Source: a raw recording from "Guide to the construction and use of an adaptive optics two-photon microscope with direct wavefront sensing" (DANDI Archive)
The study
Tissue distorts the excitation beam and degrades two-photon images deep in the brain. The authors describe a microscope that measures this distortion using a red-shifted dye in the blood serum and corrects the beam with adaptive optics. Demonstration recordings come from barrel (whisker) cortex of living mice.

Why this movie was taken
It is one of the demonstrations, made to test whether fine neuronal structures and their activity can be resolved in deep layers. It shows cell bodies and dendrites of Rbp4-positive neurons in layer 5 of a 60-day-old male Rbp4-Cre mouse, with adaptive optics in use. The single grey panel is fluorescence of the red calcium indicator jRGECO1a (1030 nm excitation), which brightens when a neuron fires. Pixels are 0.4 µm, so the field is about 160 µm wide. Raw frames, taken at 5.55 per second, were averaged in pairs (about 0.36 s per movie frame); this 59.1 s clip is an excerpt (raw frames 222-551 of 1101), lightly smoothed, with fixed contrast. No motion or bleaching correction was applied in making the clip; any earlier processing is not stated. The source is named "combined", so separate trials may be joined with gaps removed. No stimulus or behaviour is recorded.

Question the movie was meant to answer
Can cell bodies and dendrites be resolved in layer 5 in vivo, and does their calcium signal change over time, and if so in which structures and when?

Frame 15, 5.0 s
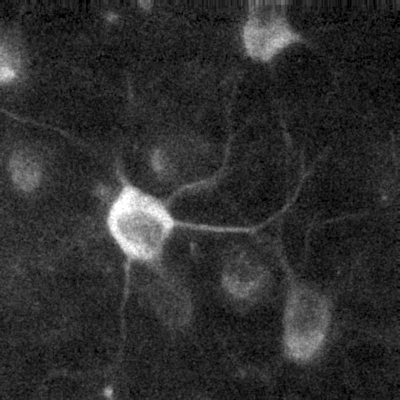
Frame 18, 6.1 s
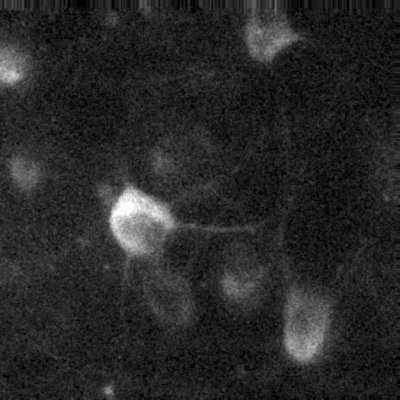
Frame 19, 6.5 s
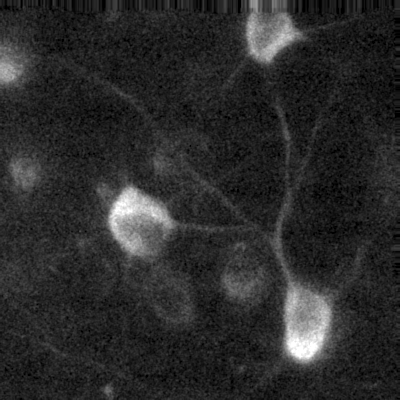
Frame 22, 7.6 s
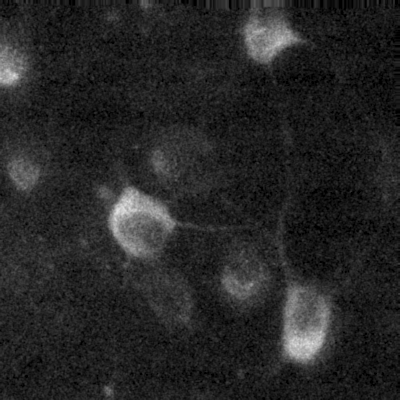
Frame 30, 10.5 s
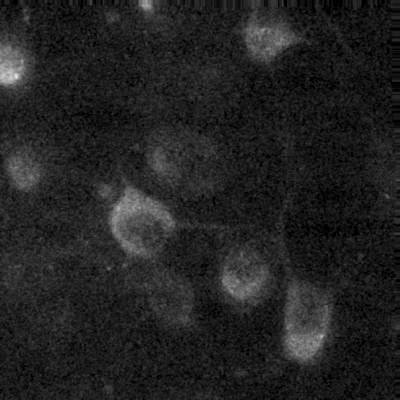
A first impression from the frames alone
The left-central neuron's three strongest bursts recur about every 20 s. Notes and frames place its full-tree bursts at 5.0-5.4, 25.2-25.6 and 45.0-45.4 s, about 20 s apart each time. The clip spans 330 raw frames of a source called 'combined'; if trials were about 110 raw frames (19.8 s; my guess, not stated), the bursts would fall at almost the same point in three trials. This could mean a hidden stimulus or trial-locked event, a slow cortical rhythm, or chance. Three events chosen afterwards are weak proof, and the bursts at 12.3, 15.9 and 18.4 s do not repeat 20 s later. The earlier reading of unrelated, individually driven firing ignored this.

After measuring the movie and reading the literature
A neuron's biggest bursts join field-wide brightenings
The three strongest bursts of one deep cortical neuron do come about 20 seconds apart, and all three coincide with the three most prominent brightenings of the surrounding tissue, but three events are too few to show a rhythm or a hidden stimulus.

Two things first. The test that would settle the 20 s question, folding all 1101 raw frames, cannot be run here, and no stimulus, behaviour or brain state is recorded. And the claim that the background leads this neuron came out weaker than I first wrote.

The first reader's timing stands. The left-central neuron has seven detected calcium events, six clear, and the three largest are at 4.7-5.4, 25.2 and 44.7-45.4 s. Measured at the steepest rise they are 20.2 and 19.8 s apart; by threshold onset, 20.5 and 19.5 s. In the dendrite the 18.4 s burst outranks the middle one.

What the first reader missed: 3 of these 3 bursts coincide with the three most prominent background brightenings, over 60 µm away and with detected neurites masked (circular shift p = 0.013, uncorrected). The rise fills all four quadrants. By absolute level two of the three only narrowly exceed other moments, and the three weaker bursts alone have no significant rise (p = 0.15). Half-rise times put the background 0.43 s ahead of the soma at 45 s, 0.23 s at 25 s, and level with it at 5 s; at 25 s the cell's own dendrite explains 0.14 s. Light from this neuron is therefore excluded as sole cause in one event of three. The 45 s rise is nearly uniform, so some added light is not fully ruled out, though distant neurites brighten too. A shared network event is my inference. Other cells take part variably: left-edge and crescent in 0 of 3, dim most clearly at 45 s.

A 20 s period is not shown. The fold (r = 0.69, p = 0.0017) vanishes outside the burst window (r = -0.18). Random, separated triples are this even 3-6% of the time, before counting the choices made. The background is not independent support, being the same events. Contrary hints are the dim cell's weak remaining fold (p = 0.019) and the background's significant 110-frame autocorrelation. Gapped trials at the guessed joins are disfavoured, weakly at the second. Movement follows two events but also occurs elsewhere.

Excerpting to three events could by itself make the spacing look regular; averaging blurs timing to 0.36 s; neither makes a field-wide rise. The paper could not be read. Neuropil bursts ahead of somata are known in striatum (PMC6338468), and coherent neuropil in V1 (PMC5519560). What remains is one layer 5 example of a known coupling, with an interval most likely due to chance.

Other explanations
1. Hidden stimulus or trial-locked event (about 20%). The deciding tests, a stimulus log and the remaining frames, cannot be run. For: roughly equal spacing; 1101 is close to 10 x 110; the other movie probably used whisker stimulation. Against: no stimulus record; variable onset (abrupt at 5 s, ramp at 25 s); left-edge and crescent cells respond in 0 of 3 events. 1101 = 3 x 367 is an equally good split.

2. Spliced trials with gaps at 110 raw frames. At the predicted joins (near frames 55 and 110) the lowest decay ratio is 0.73-0.92; deleting 8 frames (2.9 s) in five places gives 0.05-0.53. Only one cell is informative at the second join, where its control (0.53) is not far from observed values. Gap-free joins and shorter gaps are untested.

3. Slow rhythm near 0.05 Hz (about 10%). Two intervals; no fold outside the events.

4. Movement or arousal, as a cause of the population events. Image displacement follows 2 of 3 events by about 0.5-1.5 s (frames 73-79, 130-133); after the 5 s event there is also a jump at frames 18-20. Background correlates weakly with later motion (r = 0.26-0.37 at +1 to +5 frames). Motion jumps also occur elsewhere, and behaviour is unrecorded.

5. Light leak or gain (about 5-10%). The 45 s rise is almost uniform (9.3-11.1 across background bins), which counts for added light or out-of-focus fluorescence. Against gain: bright cells do not scale together (middle cell -2.0, +5.9, +8.3 at the three events; upper-left -1.9, +16.2, +20.6), though own decays and motion confound this and the two later events alone would not exclude it. Against a leak: distant neurites brighten and the rise decays over about a second.

6. Scattered light or fine dendrites of the same neuron. Not excluded at 5 s; partly at 25 s; inadequate at 45 s.

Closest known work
Nearest opened: PMC6338468 (passages), striatal cholinergic neurons, GCaMP6s: bursts of neuropil fill the field, precede somatic events (by up to 2 s on average over 44 pairs) and decay faster. Same: field-wide neuropil with somatic bursts. Differs: striatum, microendoscope, freely moving mice; here a clear lead is seen in only 1 of 3 events.

PMC5519560 (opened, passages): mouse V1 layer 2/3, neuropil correlations coherent to at least 200 µm and much higher than cell-to-cell, stronger under light anaesthesia. Differs: layer, area, visual stimuli.

PMC9950142 (opened, passages): somatosensory layer 2/3 neuropil calcium correlates with LFP under anaesthesia. It cites Bharioke 2022 (reference title only) on anaesthesia synchronising layer 5.

PMC7043026 (opened, passages): barrel cortex, local and global neuropil carry very similar information. Methods paper.

PMC8632658 (opened, passages): spontaneous and air-puff responses, barrel cortex.

PMC13171287 (search result only): 'choristers' and 'soloists'. PMC2637539, PMC7619320 (search results only): infra-slow oscillations.

What is left as new: one layer 5 Rbp4 example, at dendritic resolution, of a known kind of coupling. The 20 s interval is not established.

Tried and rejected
Narrowed after the check: 'background leads the soma in two events, so scatter is excluded' became 1 clear of 3; 'spacing agrees to one frame' became dependent on landmark; 'six bursts' became seven detected, six clear.

Other negative or contrary results: no duplicated frames. Quiet controls for distant blobs: 0 in 5 of 6, 5 blobs in the sixth, against 17, 11 and 8 at the events; the 47 s event has 6. Background autocorrelation peaks at 110 frames, p = 0.007 after scanning, expected from the first and third events but not shown to be only that. The 55-frame fold is best of all periods scanned for soma and background, and without correction for other choices. Of 7 other cells tested, 5 do not fold at 20 s (p 0.10-0.68), top is borderline (0.07), dim folds (0.0003), perhaps partly through light from the adjoining soma.

Processing: pair averaging limits timing to about 0.36 s, so sub-frame half-rises are interpolations. Fixed contrast clips the brightest soma pixels and the darkest background, and affects amplitudes, not the presence of peaks. Excerpting leaves only three events and could itself make the spacing look regular. Smoothing of 0.7 px cannot create a field-wide rise.

